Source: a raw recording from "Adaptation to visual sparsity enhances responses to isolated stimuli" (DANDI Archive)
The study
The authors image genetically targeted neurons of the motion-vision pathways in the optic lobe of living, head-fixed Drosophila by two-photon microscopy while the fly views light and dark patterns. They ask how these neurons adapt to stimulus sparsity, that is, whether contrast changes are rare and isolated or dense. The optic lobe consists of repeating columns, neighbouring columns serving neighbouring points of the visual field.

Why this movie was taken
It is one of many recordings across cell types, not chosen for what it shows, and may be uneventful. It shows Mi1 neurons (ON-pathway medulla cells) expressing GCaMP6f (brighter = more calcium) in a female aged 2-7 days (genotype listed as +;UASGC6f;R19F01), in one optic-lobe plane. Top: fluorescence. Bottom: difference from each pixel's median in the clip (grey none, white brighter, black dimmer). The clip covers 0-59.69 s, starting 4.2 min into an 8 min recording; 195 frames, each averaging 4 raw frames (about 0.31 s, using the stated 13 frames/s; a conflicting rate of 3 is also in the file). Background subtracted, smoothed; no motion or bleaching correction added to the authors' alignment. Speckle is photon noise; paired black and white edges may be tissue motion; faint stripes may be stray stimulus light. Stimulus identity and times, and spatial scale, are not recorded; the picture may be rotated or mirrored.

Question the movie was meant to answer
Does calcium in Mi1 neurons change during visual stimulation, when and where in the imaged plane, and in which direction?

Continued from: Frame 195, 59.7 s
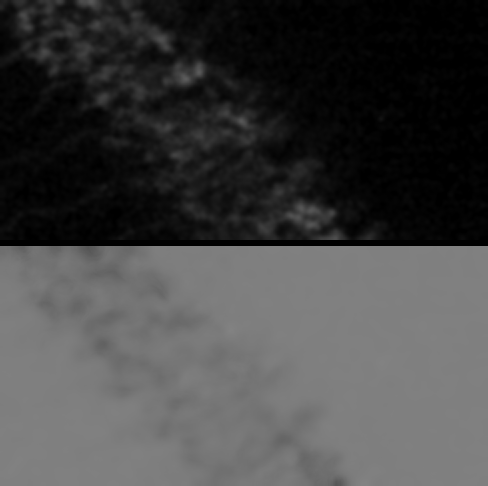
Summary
Mi1 neurons carry ON signals, one per column. In other work, L1 is their main input and brightening lifts inhibition that acts through both glutamate- and GABA-gated chloride channels [PMC6845231], so Mi1 depolarizes, admits calcium and excites T4. Here, Mi1 calcium alternates between surges and troughs across a band of probably many columns. It is highest from 27.7 to 32.6 s, peaking near 30.8 s at about three times the median. It roughly doubles at 3.1, 10.8, 14.5, 17.2, 24.6 and 45.2 s, and rises more weakly at 8.3, 37.5, 51.7 and 52.9 s. Most arbors are low at 5.5, 16.0, 40.3-41.2, 48.0-49.5 and 53.8-55.7 s. At 16.9-17.5 s a surge passes from upper to lower columns in about 0.6 s, and more weakly again at 51.4-52.0 s; at 30.5-31.1, 42.5-42.8 and 46.5-46.8 s activity moves from lower to upper. The long elevation probably reflects repeated ON input that outpaces calcium clearance. Moving or patchy ON input is the likeliest driver, with fading drive and renewed inhibition probably ending each surge. Behavioural state may add a shared component, and small tissue shifts accompany some changes, the largest at 44.9-45.2 s. All speeds assume the stated frame rate.

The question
The movie answers this partly. Mi1 calcium clearly changes, in both directions around the clip median: nearly the whole band is above it at 24.6 and 30.8 s and most is below it at 16.0, 41.2 and 55.1 s. Changes are confined to the arbor band and its thin axons, sometimes shared and sometimes column by column (16.9, 17.2, 17.5 s). They persist when the arbors are followed through their small shifts, which argues against movement as the main cause, and bleaching cannot explain repeated recovery. The movie cannot show which contrast changes drove these events, because stimulus times are missing. Values below median are not proof of inhibition, since surges hold that median at two to three times the lowest level. Adaptation to sparsity cannot be judged.

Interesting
1. Activity crosses the array in opposite orders. The upper columns lead by about 0.3 s between 12 and 20 s, mainly through the 17 s sweep; the lower columns lead by about 0.3 s between 42 and 49 s, and also at 30.5-31.1 s. This probably reflects the stimulus path rather than fixed column kinetics. I am confident of both orders, less so that one moving edge made each. Mapping each column's receptive field, then moving bars both ways with faster imaging, would test it.

2. The upper axon-side corner flashes at 41.8 s, almost alone, and leads the 16.9 s surge. It could receive local ON input or have higher sensitivity. Confidence is low to moderate, because it lies at the frame edge and the tissue shifts away from the axon side at both moments. Local flashes of equal contrast, with a calcium-insensitive reference label, would separate these.

3. As the elevations ending near 4.6 and 33.2 s drain, middle clusters on the axon side fall later than the opposite edge; the falls near 12, 15, 18, 47 and 52 s show no such lag. If both sides belong to the same cells, some Mi1 compartments may clear a long calcium load more slowly. This is speculative: they may be different columns, and a similar small shift accompanies both falls. Sparse single-cell labelling with fast imaging of several medulla layers, plus voltage imaging, would test it.

